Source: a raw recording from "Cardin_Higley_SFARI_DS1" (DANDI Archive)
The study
MeCP2 regulates gene expression; its loss causes Rett syndrome and its excess MECP2 duplication syndrome. Widefield calcium imaging compares large-scale neocortical activity in awake, head-fixed control, MeCP2 knock-down and MeCP2 overexpression mice.

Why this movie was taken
It is one recording of many, from female mouse 405 (CRISPR MeCP2 overexpression), and was not chosen for what it shows. The dorsal neocortex, both hemispheres, is seen from above. GCaMP brightens with pooled neural activity; the authors corrected for blood flow. Left: fluorescence. Right: dF/F against each pixel's mean in this clip, black -3.1% to white +5.5%, so no change is dark grey. Clip 0 to 59.7 s, 200 frames about 0.3 s apart, each averaging 3 raw frames (10 Hz). Every 4th image line was used, then enlarged; dF/F was smoothed. Motion and bleaching were not corrected. Midline and rear-vein changes are likely residual blood signal; mottling is noise. Scale not recorded; the view may be rotated or mirrored. No stimulus is listed. The wheel log shows running mainly at about 6-10 s and 22-26 s; face movement is higher around these times and highest at 56-60 s.

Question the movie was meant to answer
How does activity across the dorsal cortex vary over time and space in this animal, and does it relate to running or face movement?

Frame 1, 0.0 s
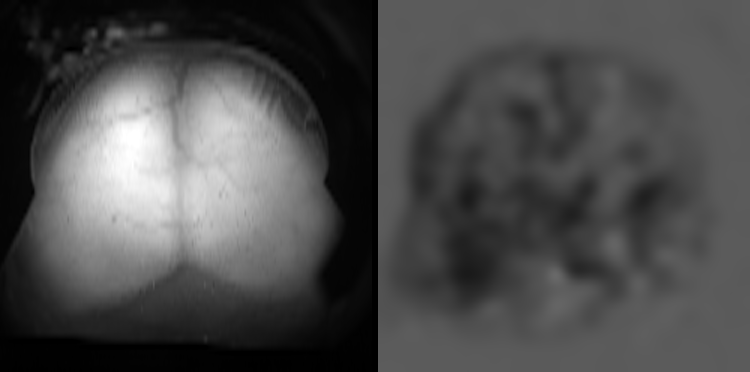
The dorsal neocortex of an awake mouse is near or slightly below its average activity for this minute, with no strong cortex-wide event under way. dF/F is patchy: the lowest patches lie in posterior-lateral cortex of one hemisphere and in smaller lateral and midline zones, while the slightly raised spots at the rear may be residual blood signal along the veins. One frame cannot separate weak local differences from noise.

The two hemispheres meet along the midline, where a large venous sinus runs, and diverge at the rear, so motor areas probably lie in front, somatosensory cortex at the sides and visual cortex behind. Raw fluorescence is uneven, but this reflects GCaMP expression, illumination and vessels rather than activity. Each pixel pools calcium entering many neurons as they fire, including their dendrites and axons, so a brightening means a population became more active.

In other mouse studies, callosal and thalamic connections tend to keep matching areas of the two hemispheres in step, and neuromodulators such as acetylcholine and noradrenaline raise cortical activity around movement. MeCP2 regulates many neuronal genes, so its excess could alter this coordination. The clip tests how activity varies around running and face movement; a single animal cannot show an MeCP2 effect.

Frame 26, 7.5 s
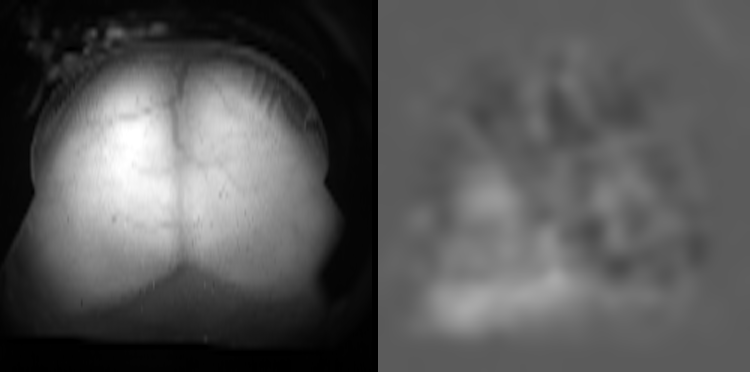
Cortical populations move from a quiet state to a more active one as the mouse starts running. Until about 5.7 s most of the cortex stays below its average for the minute, with troughs near 1.8 s and, deepest, at 5.4 s, apart from a brief flash along the rear veins at 0.6 s and a paired frontal rise near 2.7-3.0 s. At 6.0 s central cortex of both hemispheres leaves the trough within one 0.3 s step, and by 6.3 s matching central-lateral patches, probably limb or trunk somatosensory cortex, are about 1% or more above average.

The timing fits the logged run from about 6 s, and face movement rises with it. Limb feedback through the thalamus, motor signals and arousal-linked acetylcholine and noradrenaline could all contribute, and callosal or shared thalamic input could explain the symmetry; the movie cannot separate them.

Lateral frontal cortex only recovers to about average and is near or slightly below it at 7.5 s, while one hemisphere stays raised in its central and posterior parts. The brightest band follows the rear margin and posterior midline, so residual blood signal or movement probably exaggerates this asymmetry. The central patch, away from the large veins, is better evidence of neural activity.

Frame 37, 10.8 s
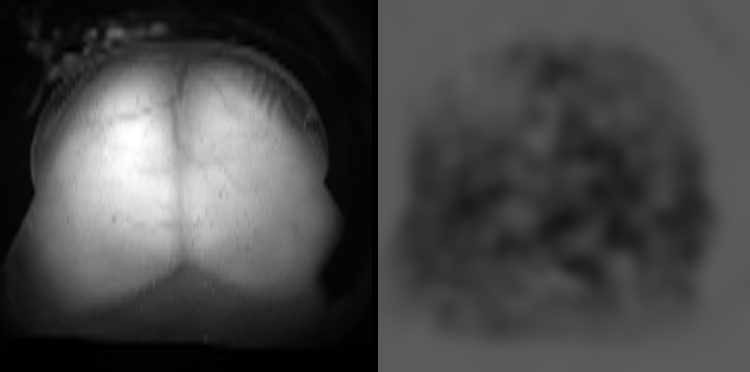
Cortical populations hold a modest, patchy rise through the rest of the run, then drop together below their average for the minute as running ends. The posterior asymmetry seen at 7.5 s fades within about a second, so it was not a lasting hemispheric difference. Central patches in both hemispheres stay raised, unevenly, until 9.6 s, which fits continued limb feedback and motor-related input to probable somatosensory cortex. The midline and rear margin also brighten at 9.6 s, but this is probably residual blood signal.

At 10.2 s much of the cortex is near average; by 10.8 s nearly all of it is low, deepest in central and lateral areas and least in one frontal region. A drop this fast and bilateral suggests that a shared drive was withdrawn, probably thalamic or arousal-linked, with calcium then cleared from the neurons. Because the rear margin dims too, imperfect correction for blood flow or movement could deepen it.

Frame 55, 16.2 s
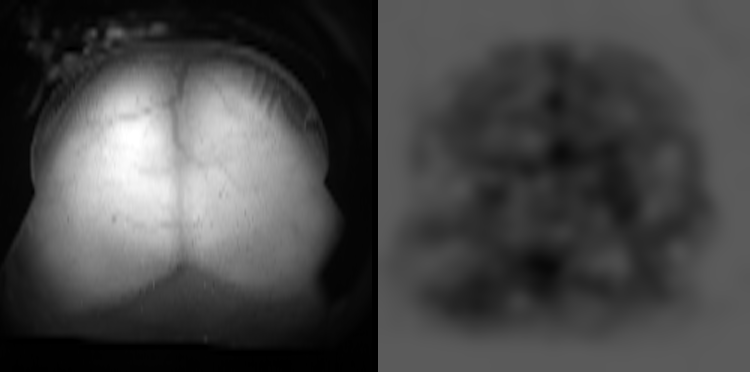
The cortex stays mostly below its average for the minute after the run, as expected in quiet wakefulness, when limb feedback and arousal-linked drive are lower. The drop deepens to a trough near 11.7 s, about two seconds after running stops. Because the midline and rear margin are darkest then, part of this dip is probably vascular: running dilates cortical vessels with a lag, and the extra haemoglobin absorbs light. The earlier fall over central cortex is better evidence of reduced firing.

Recovery is uneven. Lateral patches in both hemispheres, probably somatosensory cortex, are less depressed at 11.7 and 13.5 s. Both hemispheres briefly return near or slightly above average at 14.4 s, then are low again by 15.3 s. With no running logged, this could be a spontaneous fluctuation in shared thalamic or arousal input, but so brief and diffuse a change could also be residual blood or movement signal. At 16.2 s the posterior midline and one posterior-lateral area are among the lowest.

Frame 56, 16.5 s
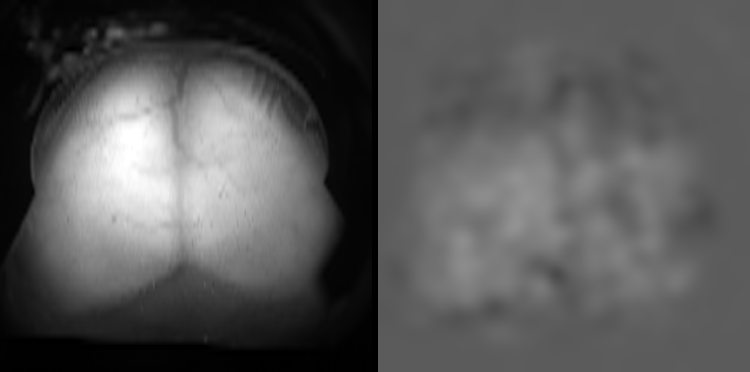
Populations across central and posterior cortex of both hemispheres become more active almost together, lifting dF/F from about 1.4% below average to modestly above it within one 0.3 s step. Frontal cortex also recovers, but stays mostly near or below average, so the rise favours probable somatosensory and visual areas. No running is logged, but face movement averages about twice its earlier resting level around this time (28 over 16-18 s, against 10-15 before). A facial or postural movement, with the arousal that accompanies it, is therefore a leading explanation. In other mice, cholinergic and noradrenergic axons across dorsal cortex rise with whisker movement even without walking (PMC10238096). A purely internal fluctuation shared through the thalamus remains possible, because the log is too coarse to align the two within a second.

The step is faster than typical blood-volume changes, and its weaker frontal part argues against a uniform illumination change, but brain motion or imperfect correction could contribute. A central-lateral patch in one hemisphere stays lower than its surroundings, suggesting uneven recruitment; the dim posterior midline is probably vascular. One frame cannot show whether this outlasts the brief rise at 14.4 s.

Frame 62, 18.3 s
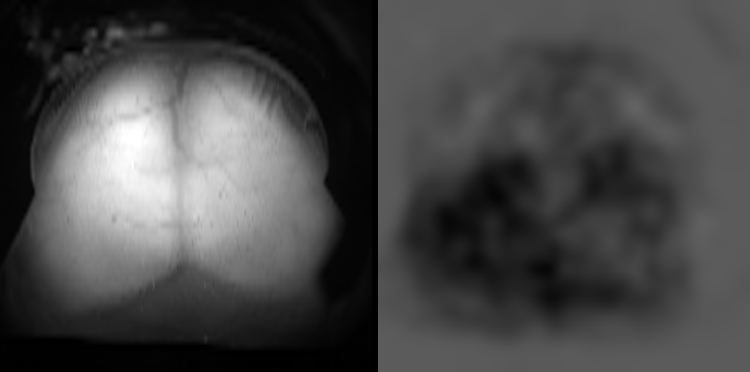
Central and posterior populations complete a synchronised burst of about a second and then fall well below average, so the rise at 16.5 s was a real, larger event than the one at 14.4 s. Activity peaks near 17.1 s in probable somatosensory and visual areas of both hemispheres, at about 2-3% above average. Frontal cortex rises later, by 17.7 s, although the bright rim around the cortex then suggests some movement or blood signal.

The fall starts at 17.7 s in central cortex of the hemisphere with brighter raw fluorescence, spreads at 18.0 s, and involves both hemispheres by 18.3 s, while frontal-lateral cortex stays near average. Running did not drive this burst, but face movement was raised while it occurred, so brief arousal or facial sensory and motor signals could have recruited the neurons. Loss of that drive, inhibition or adaptation probably then quieted them as GCaMP calcium decayed. An internal wave of excitation is the rival explanation. The speed and frontal sparing argue against blood volume alone, but the dark posterior midline is probably partly vascular.

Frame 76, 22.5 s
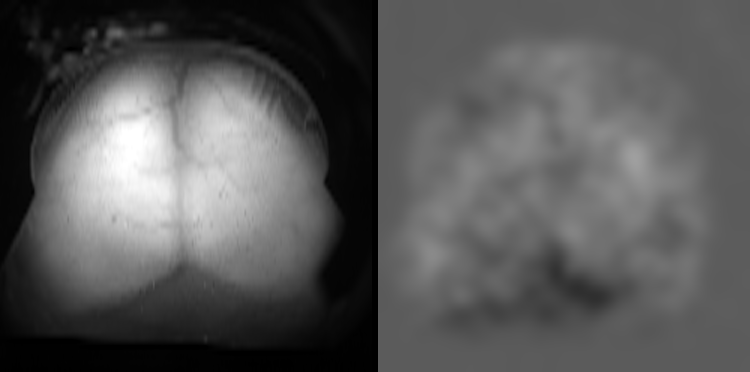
Cortical populations leave the quiet state and become more active again around the start of the second run. First, the trough after the burst deepens and reaches frontal cortex at 18.6 s, so the frontal sparing seen at 18.3 s was only a brief delay. The frontal midline and rim darken in the same step, so part of this late frontal fall is probably vascular. Frontal and some central areas recover to about average at 19.8 s, but matching central patches in both hemispheres are low again at 20.4 s. This paired rebound and relapse suggests that shared thalamic or callosal input still fluctuates during quiet wakefulness.

Activity returns to about average by 21.6 s and is modestly above it over frontal, central and lateral cortex at 22.5 s. Face movement is rising again, while the wheel averages only 1 cm/s over 22-24 s and 9 cm/s over the next two seconds. Arousal-linked neuromodulators, facial movement and preparation to run could therefore add drive before much limb feedback exists; the log is too coarse to say whether cortex led movement. The strongest patch is central-lateral in one hemisphere, probably somatosensory. The posterior midline and adjacent rear cortex stay low, probably partly from residual blood signal.

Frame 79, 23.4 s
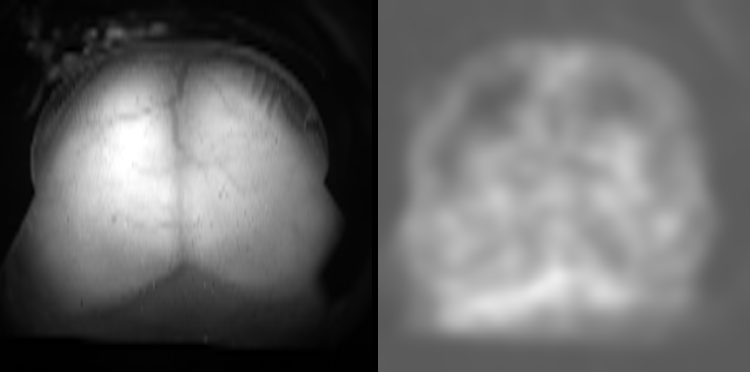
Central cortex is now strongly active in both hemispheres, beyond the modest rise at 22.5 s, around or just before the main part of the run. By 22.8 s, populations in matching central areas, probably limb and trunk somatosensory with adjoining motor cortex, are nearly 3% above average; at 23.1 s the rise strengthens toward the midline, while posterior cortex lags. Because the wheel averages only 1 cm/s over 22-24 s, limb feedback from running is unlikely to be the whole cause. Face movement is raised in the same period, and in other mice cholinergic and noradrenergic axons become active before walking begins (PMC10238096), so arousal and motor signals could start the rise.

At 23.4 s central-lateral patches stay raised and posterior cortex brightens, while paired frontal-lateral areas rise least and sit near average. At 7.5 s, during the first run, frontal cortex was also the least raised, so weaker frontal recruitment may recur, through less drive or local inhibition; two runs are too few to be sure. The brightest signal appears within 0.3 s along the rear margin and posterior midline, together with a rim around the cortex, so brain movement or residual blood signal probably exaggerates the posterior rise. Elsewhere, large draining veins lose haemoglobin early in locomotion (PMC11931294), which would brighten them in this way. The central rise came first and is better evidence of firing.

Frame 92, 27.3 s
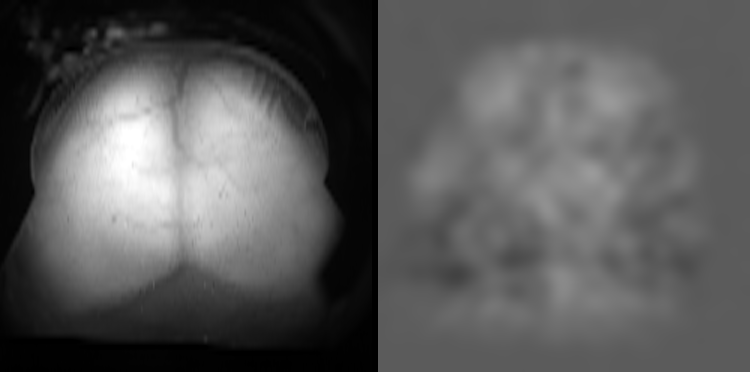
Activity peaks across central and posterior cortex as the second run gets under way, then shifts to frontal cortex as it ends. At 23.7 s populations throughout probable visual and somatosensory areas of both hemispheres are about 3-4% above average, the strongest moment so far, although the saturated posterior midline shows a large vein or movement signal on top. Paired frontal-lateral areas stay near average, with only small patches below it at 24.3-24.9 s. By 24.6 s the rise has weakened but persists in posterior-lateral cortex even though the posterior midline darkens. This separation from the large veins makes the posterior rise more convincingly neural than it looked at 23.4 s. In other mouse studies the effect of running differs between areas: voltage imaging shows primary visual cortex depolarised and then hyperpolarised, but somatosensory cortex only hyperpolarised (PMC5883328). Arousal alone therefore need not explain this pattern; limb feedback could excite somatosensory cortex, while weaker drive or inhibition limits frontal cortex.

Activity is patchier at 24.9-25.2 s and peaks again at 25.8 s, though the bright rim and midline then suggest some movement or blood signal. At 26.4-27.0 s matching frontal areas become the most active, reaching about 3% at 26.7 s as posterior cortex returns near average; by 27.3 s they remain modestly raised while posterior-lateral areas are slightly low. Stopping-related motor activity or face movement could supply this frontal drive, but the movie cannot tell which.

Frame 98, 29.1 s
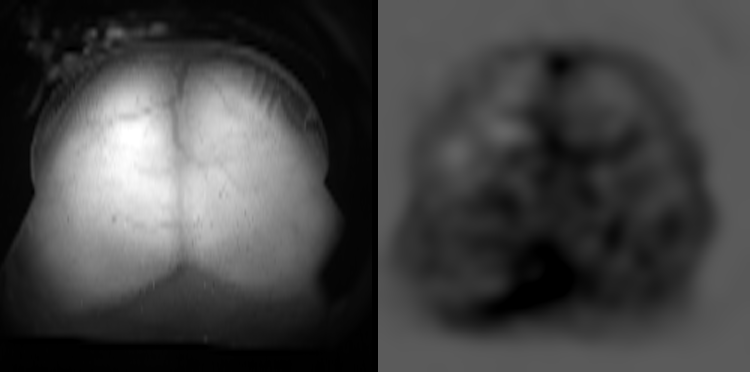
Cortical populations lose the drive that accompanied the second run and fall well below their average for the minute, repeating the drop after the first run. The paired frontal rise fades by 28.2 s, so it was brief. Central cortex of both hemispheres is already lowest at 28.5 s, while the outer cortex stays near average; by 28.8 s the fall reaches most areas, and it deepens at 29.1 s. Withdrawal of limb feedback and waning arousal-linked drive could reduce firing, after which GCaMP calcium decays.

The midline, rear margin and rim brighten at 27.9-28.2 s, then the midline and rear turn darkest at 29.1 s. This swing along the large veins is probably residual blood signal or movement and exaggerates the final trough; the earlier central fall is better evidence of neural quieting.

At 29.1 s two frontal-central and lateral patches in the hemisphere with brighter raw fluorescence stand slightly above average. Local sensorimotor activity could explain them, but one frame cannot confirm it.

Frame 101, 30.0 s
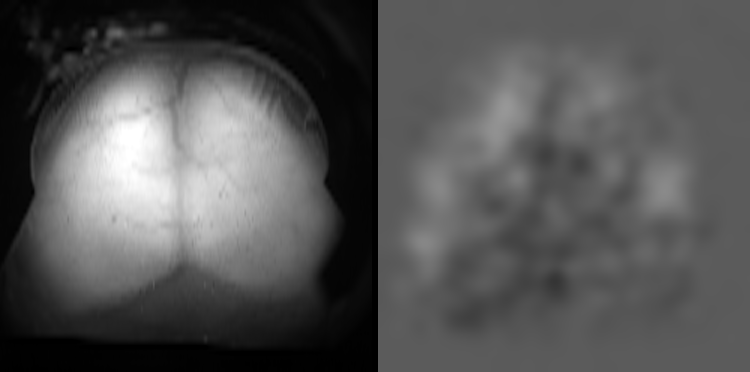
Cortical populations come out of the post-run trough, with probable somatosensory and frontal areas leading and posterior cortex lagging. The low first deepens at 29.4 s, about three seconds after running stops. The midline, rear margin and rim are darkest then, so lagging blood volume or brain movement probably adds to it, as at 11.7 s.

The frontal-central and lateral patches noted at 29.1 s stay brighter than their surroundings through 29.4 and 29.7 s, so they were not one-frame noise; local sensorimotor firing probably persisted there while neighbouring cortex was quiet. By 30.0 s lateral patches in both hemispheres and a frontal strip in one are modestly above average, while posterior and near-midline cortex is near or slightly below it. Running is absent and face movement is among the lowest of the minute, so shared thalamic or callosal input is a likelier source of this paired lateral rise than behaviour, though a very brief movement could be hidden in the two-second averages. The rim darkness clears in the same 0.3 s step, so the cortex-wide part of the recovery may not be all neural.

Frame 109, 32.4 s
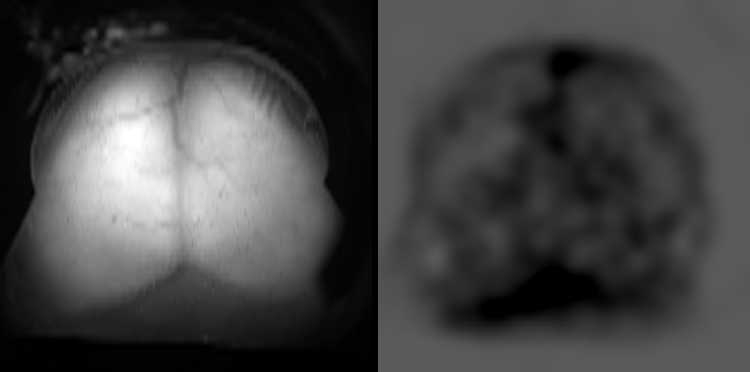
Cortical populations complete their brief recovery by 30.3 s, then lose it, and the view ends dominated by a signal that is probably largely vascular or from brain movement. At 30.3 s frontal and lateral areas of both hemispheres are modestly raised, while posterior cortex of one hemisphere still lags. This extends the frontal and lateral lead seen at 30.0 s and fits shared thalamic or callosal drive.

By 30.9-31.2 s the rim, midline and rear margin are brightest, while matching central patches slip back toward average, so neural drive there was probably already waning. Most cortex is below average by 32.1 s. At 32.4 s the rear margin and frontal midline are darkest, whereas small posterior-lateral patches in both hemispheres stay near average, perhaps through persisting local firing.

This bright-then-dark swing resembles that at 27.9-29.1 s, but no running is logged just before it. That weakens the earlier suggestion that such troughs are specifically delayed effects of running; spontaneous changes in vessel tone or small movements could also produce them.

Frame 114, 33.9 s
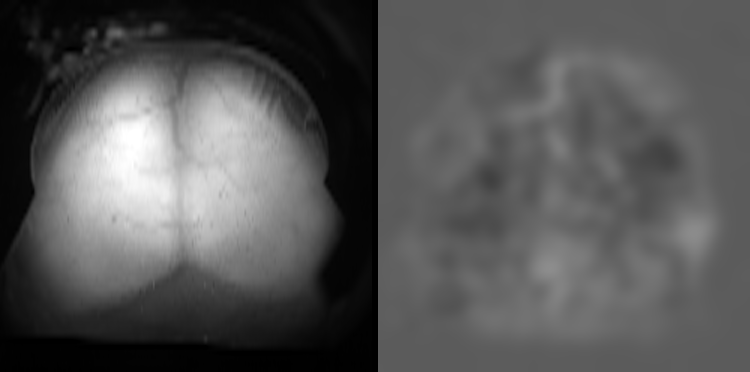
Most cortical populations return toward their average without a strong new burst, and the vascular or movement-related signal that dominated at 32.4 s clears. The trough first deepens at 32.7 s, when the rear margin, frontal midline and rim are darkest, then lifts by 33.3 s. Because these vein-rich zones swing most, much of the fast recovery is probably not neural.

Matching frontal-central patches stay less depressed at 32.7 and 33.0 s, so paired sensorimotor populations may have kept firing through shared thalamic or callosal input. That advantage is gone by 33.6 s, when central-lateral areas of both hemispheres, probably somatosensory, remain below average. This fits weak drive in quiet wakefulness, with no running logged.

One posterior-lateral patch stays raised from 33.3 to 33.9 s, suggesting local firing in lateral sensory cortex, though its place at the cortical edge makes movement a rival explanation. The thin line brightening along the frontal midline and a side branch at 33.9 s follows vessels and is probably residual blood signal.

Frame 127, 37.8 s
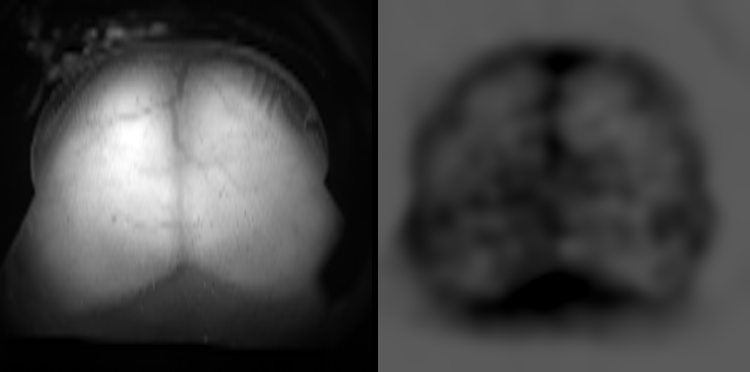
Sensorimotor populations in both hemispheres briefly become more active, then a probably non-neural swing takes over. Central-lateral areas that were low at 33.9 s rise by 34.2 s together with the posterior midline, and at 34.5 s they stay 1-1.5% above average although the rear veins have faded. By 35.1 s the rise forms roughly matching oblique bands in probable somatosensory cortex, while near-midline and rear cortex fall. Opposite changes in neighbouring areas suggest real firing. The wheel averages 1 cm/s over 34-36 s and face movement is slightly raised, so a small postural or facial movement is a plausible source, with shared thalamic or callosal input as the alternative.

At 36.0-36.6 s the rim, frontal midline and posterior cortex brighten while parts of central cortex slip back. By 37.8 s the whole cortex is low, darkest at the rear margin, frontal midline and rim. This is the third such bright-then-dark swing since 27.9 s, and the second not preceded by a sustained run, so a recurring vascular fluctuation or brain movement is likelier than cortex-wide silencing. Darkening around the whole rim argues against a simple sideways shift. Paired frontal patches are less depressed, as at 32.7 s, so this sparing may belong to the swing rather than to persistent firing, as I suggested then.

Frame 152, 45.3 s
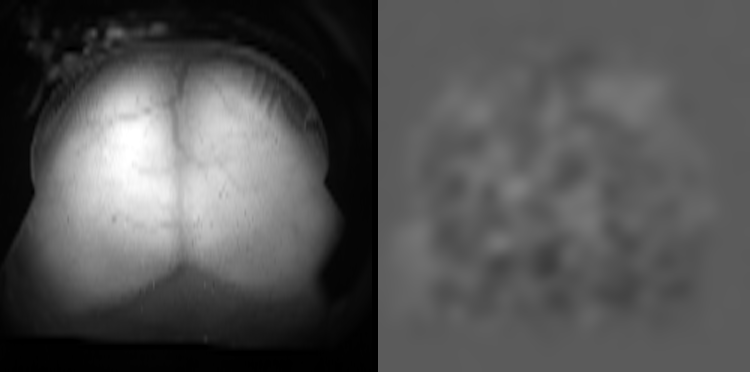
Cortical populations settle into quiet wakefulness, with small local fluctuations and no cortex-wide burst, as expected with no running logged. The swing at 37.8 s has largely cleared by 39.0 s. The rear margin and central midline dip more weakly at 40.2 s, probably from residual blood signal. A stronger cortex-wide dip follows at 42.0-42.6 s, to about 1.4% below average, with the rear margin, frontal midline and rim darkest at 42.3 s. It clears within 0.3 s, so it is probably a smaller vascular or movement-related dip like the earlier ones.

Matching central patches, probably limb or trunk somatosensory cortex, are low at 39.0, 42.9 and 44.1 s and lowest near 44.4-45.0 s, while posterior cortex is near or slightly above average at the first two times. This paired, recurring low away from the rear veins is better evidence of reduced firing than the swing was. These areas brightened during running, so absent limb feedback and weak shared thalamic drive could explain it.

The hemispheres differ briefly at 41.4 s, when the one with dimmer raw fluorescence is lower. By 45.3 s most cortex is near average and the central lows have faded into mottling; a raised frontal patch in that same hemisphere could be local motor activity, but one frame cannot confirm it.

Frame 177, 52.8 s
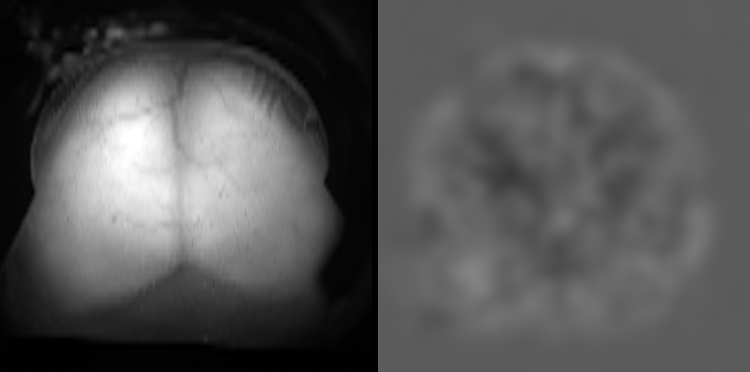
Cortical populations pass from quieting into a clear bilateral burst and back without logged running. At 46.5 s nearly the whole cortex falls well below average, so the frontal patch seen at 45.3 s did not last. Central areas are among the darkest while the rear margin is relatively spared, unlike the swing at 37.8 s. This makes some real loss of firing plausible, although the dark frontal midline suggests a vascular contribution.

At 48.6-48.9 s matching central patches in both hemispheres, probably limb and trunk somatosensory cortex, rise nearly 3% above average, about as strongly as in the burst at 17.1 s, and fade to a modest rise by 49.2 s. The central patches lead before the rear veins brighten, so this is good evidence of firing. Face movement is raised then (23 over 48-50 s, against 13 before), so a facial or postural movement and its arousal could drive the burst. At 50.4-51.0 s activity favours paired frontal-lateral bands, while posterior cortex is slightly low. A similar shift to frontal cortex ended the second run, so this recurrence weakens my suggestion that stopping drove it; facial motor activity is a better candidate.

Most cortex is low again at 51.6 s, with the frontal-lateral areas least depressed. By 52.8 s it is near average, but matching central patches remain low, consistent with weak somatosensory drive at rest.

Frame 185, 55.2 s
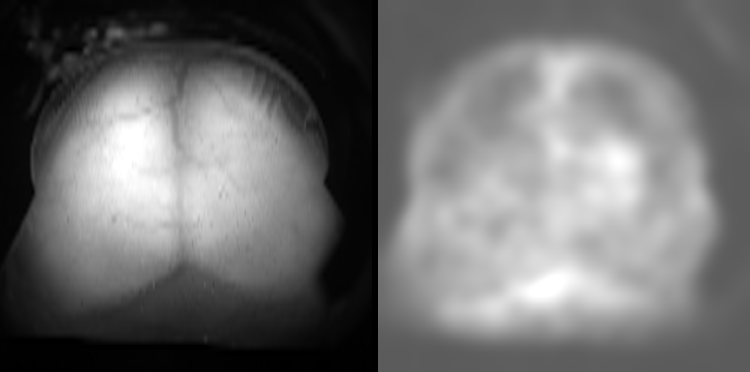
Cortical populations swing through a brief rise and fall, then become strongly active together just before the period of highest face movement. At 53.1-53.4 s activity rises across both hemispheres, most in posterior cortex (2-3% above average), with the rim and veins brightening too. By 54.0-54.3 s frontal cortex and the midline are modestly low, while posterior-lateral cortex stays near average. The rear margin and midline are darkest then, so residual blood signal probably deepens this dip. Logged face movement is ordinary during this first rise, so not every broad rise follows it.

Activity is about 1% above average at 54.9 s, then jumps to about 3% within 0.3 s. The strongest cortical patch at 55.2 s is central-lateral in the hemisphere with dimmer raw fluorescence, probably somatosensory cortex; its counterpart rises less, and paired frontal areas rise least, as early in both runs. The wheel averages only 1 cm/s over 54-56 s, so the pattern does not require a run. Arousal-linked neuromodulators, or sensory and motor signals from a face or body movement, could recruit these neurons.

The rear margin, midline and rim brighten too, so movement or blood signal probably inflates the cortex-wide jump. The separate central-lateral patch is better evidence of firing.

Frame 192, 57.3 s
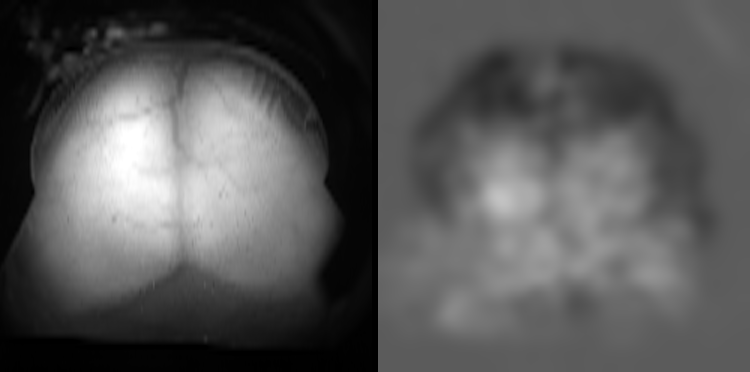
Sensorimotor populations sustain a strong burst for more than a second as the period of high face movement begins, and its focus passes from one hemisphere to the other. Central-lateral cortex in the hemisphere with dimmer raw fluorescence intensifies at 55.5 s and its activity extends toward the midline at 55.8 s. At 56.1 s a roughly matching patch has also become intense in the other hemisphere; by 56.4 s that patch is the stronger, and it stays so while fading to 57.3 s. Limb or body movements felt first on one side, such as a postural shift or grooming, could do this through crossed thalamic input. The wheel turns slowly backward on average over 56-58 s, which fits such a shift, though no limbs are visible. Callosal relay is an alternative, but in other awake mice callosal coupling of the barrel cortices weakens during whisking (PMC8253780).

Paired frontal areas rise least throughout, return to near average at 56.4 s and fall about 1% below it by 57.0-57.3 s while central and posterior cortex remains active, suggesting weaker drive or local inhibition. The posterior midline stays very bright to 56.4 s and the rim darkens by 57.3 s; both are probably vascular or movement-related, and the rim exaggerates the final frontal low.

